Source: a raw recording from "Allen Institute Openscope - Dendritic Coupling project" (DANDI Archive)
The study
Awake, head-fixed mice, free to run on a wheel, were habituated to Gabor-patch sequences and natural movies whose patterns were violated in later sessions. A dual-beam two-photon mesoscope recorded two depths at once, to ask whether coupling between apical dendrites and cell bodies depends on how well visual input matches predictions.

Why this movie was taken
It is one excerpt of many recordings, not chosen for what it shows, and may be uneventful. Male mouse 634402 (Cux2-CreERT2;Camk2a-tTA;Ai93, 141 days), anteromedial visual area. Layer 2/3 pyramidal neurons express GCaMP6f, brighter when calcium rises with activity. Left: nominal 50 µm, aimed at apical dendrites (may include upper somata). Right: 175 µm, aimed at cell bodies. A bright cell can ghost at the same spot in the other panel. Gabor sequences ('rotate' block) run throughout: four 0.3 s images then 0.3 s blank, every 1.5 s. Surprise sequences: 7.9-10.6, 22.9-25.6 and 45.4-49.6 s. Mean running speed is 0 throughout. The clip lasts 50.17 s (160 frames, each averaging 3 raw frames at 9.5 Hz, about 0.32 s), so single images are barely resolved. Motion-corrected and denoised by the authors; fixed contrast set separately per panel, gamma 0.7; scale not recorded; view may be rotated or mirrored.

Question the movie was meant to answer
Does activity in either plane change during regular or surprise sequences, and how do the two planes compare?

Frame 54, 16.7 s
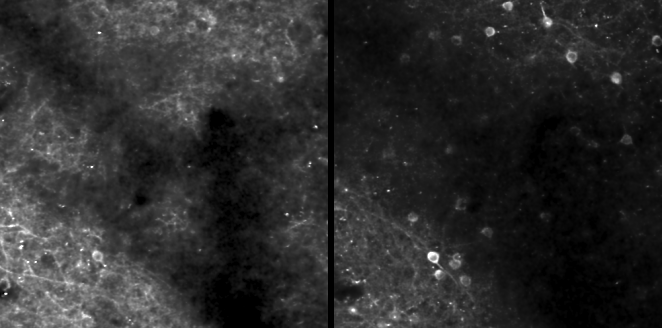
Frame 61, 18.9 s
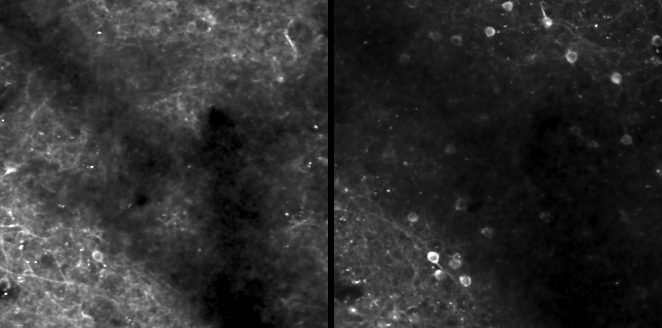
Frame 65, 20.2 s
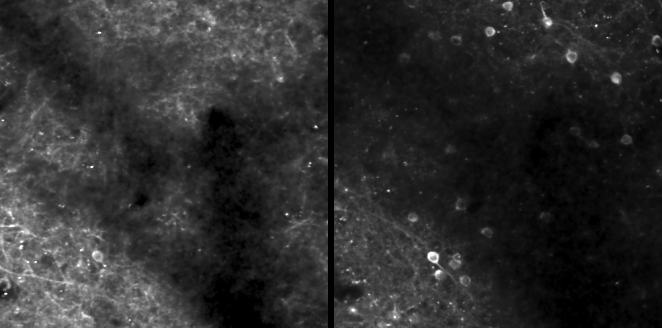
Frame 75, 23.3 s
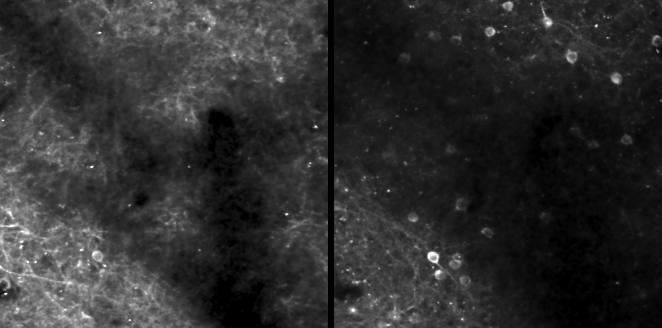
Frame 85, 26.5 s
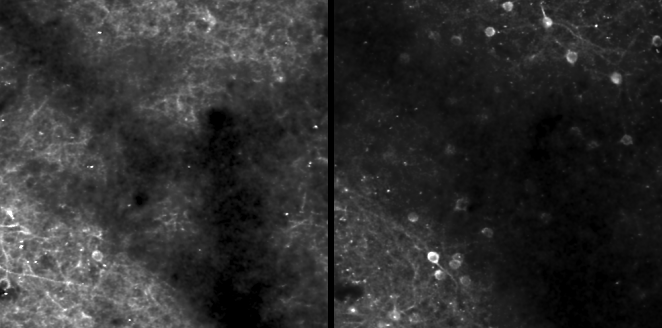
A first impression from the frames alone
Shallow dendrite and a laterally offset deep soma are active together three times, a candidate tuft-soma pair. The notes record the dendrite rising at 12.0, 18.9 and 47.0 s, with the edge-cut soma rising in the same frame or the next each time. Neither clearly fired alone. The positions differ between planes, so the beam ghost does not explain it. Backpropagating spikes into a tuft would look like this. But the relative amplitudes changed between events and the soma outlasted the dendrite at 19 s, which would also fit two co-driven cells or a branch with variable invasion. The timing is seen, the connection is inferred, and the pair was chosen after seeing it.

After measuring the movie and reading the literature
Shallow dendrite and offset deep cell flash together
In one 50-second clip from a resting, awake mouse, a thin branch near the brain surface and a cell body deeper and well to one side brightened together three times, but a clip from eight days earlier did not convincingly repeat it, so whether they are one neuron is unresolved.

The tests that would decide whether this is one neuron, full-rate traces over the whole session and tracing through a z-stack, could not be run. The one further test available, the same field eight days earlier, came out mostly against the pairing.

What is seen is sound. In this clip one thin shallow dendrite and one deep soma cut by the right edge each have three large calcium transients, and all three coincide to the frame (40, 62, 151). Ghosting, motion and focus change do not explain it. Several other shallow patches on the soma's side join in, as branches of one tuft would.

How unusual is that? The pair was chosen after it was seen, and correlation alone is weak because sparse events give many high values by accident. Requiring every event to match leaves only this soma, with three dependent shallow patches, against 0.055 matches in shifted data. But the match holds in only 3 of 6 threshold settings. The excess over chance is real at those settings but not robust.

In the earlier clip the dendrite position and two patches brighten with the soma once, at frames 26-27. Counted over all events, coincidence is not above chance for two of three sites (2 of 5, p 0.15; 2 of 7, p 0.29). The third reaches 3 of 5 (p 0.048) but is confounded by a neighbouring cell. One patch has a strong event without the soma, and each of the two patches is absent from 6 of 8 soma events. The dendrite is not clearly in focus that day, so this neither repeats nor refutes the pairing. In the main clip, too, the top of the dendrite has its largest transient, at frame 93, without the soma, possibly from a crossing process.

Backpropagation is not supported. The dendrite's half-rise leads in 3 of 3 events by 0.5-0.7 frame, and one patch nearly fails in the soma's largest event. The lead is shorter than a frame in averaged, denoised data, and slow somatic kinetics (layer 5) could contribute, although two control cells do not show it. These features fit separate cells at least as well: another soma shares two of the three events.

I put separate co-driven neurons at about 47% and one neuron with a variably active tuft at about 43%. Cause and connection are untested, and nothing can be said about surprise.

The record reports no such result and no paper on this dataset was found. Coincident soma and dendrite events in layer 2/3 are already published with traced anatomy. What remains is one candidate pair in area AM worth checking in the full recording.

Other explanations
1. Tuft of an unseen neuron beyond the right edge, with the soma co-active: about 8%, inseparable from co-driven cells without a z-stack.
2. Ghost, motion, focus or denoising: about 2% for the co-timing itself. Denoising, 3-frame averaging and 0.32 s frames could however distort the sub-frame lag and small amplitudes.
3. Backpropagation within one cell: not shown. The dendrite leads in 3 of 3 events and amplitudes do not follow the soma; slower somatic kinetics, reported in layer 5, could produce the lead, so it is not refuted.
4. Dendrite-first event within one cell: about 6%, part of the 43%. In two control cells, 5 events, soma and deep dendrite half-rises differ by -0.13 to +0.34 frame and the shallow dendrite of one cell rises 0 to 0.74 frame after its soma. These controls are brighter, nearer and partly clipped, with clipped pixels excluded.

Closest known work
Nearest: PMC6821494 (opened by passages). Soma and up to 300 um of dendrite imaged together in L2/3 neurons of mouse motor cortex; most dendritic transients coincide with global events, and independent ones are rare. Same: coincident soma and dendrite events with GCaMP6f. Differs: traced anatomy, motor cortex, a task. What is left as new here: only an unproven pair in another area.
PMC6974354 (opened by passages): L5 neurons in V1. Nearly all tuft events have somatic events, about 40% of somatic events are lost toward the tuft, 3% of events are branch-specific, somatic kinetics are slower. Differs: layer 5, identified cells. A branch event without the soma, as on day 133, would be rare under this pattern.
PMC13050696 (opened by passages): review of variable backpropagation, mainly L5 and CA1.
PMC10860604 (opened by passages): predecessor study.
PMC10192216 and PMC9233502 (not opened, abstracts only): predecessor dataset; L2/3 tuft and basal dendrites in auditory cortex.

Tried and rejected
Beam ghost: rejected. Motion or focus: rejected, shifts at most 0.1 px, local structure stable. Clipping as the cause of the lag: rejected, the lag persists in unclipped pixels. Correlation as proof: rejected, many spurious pairs. Event matching as firm proof: weakened, 3 of 6 threshold settings. Day-133 recurrence as replication: withdrawn, not above chance for two of three sites and confounded for the third. Other somata as partner: (319,59) joins event 2 only, (131,281) misses event 3. Link to surprise: 1 of 3 events falls in a surprise window, no inference. Soma outlasting the dendrite (event 2) does not count against one cell, because control somata also outlast their dendrites.

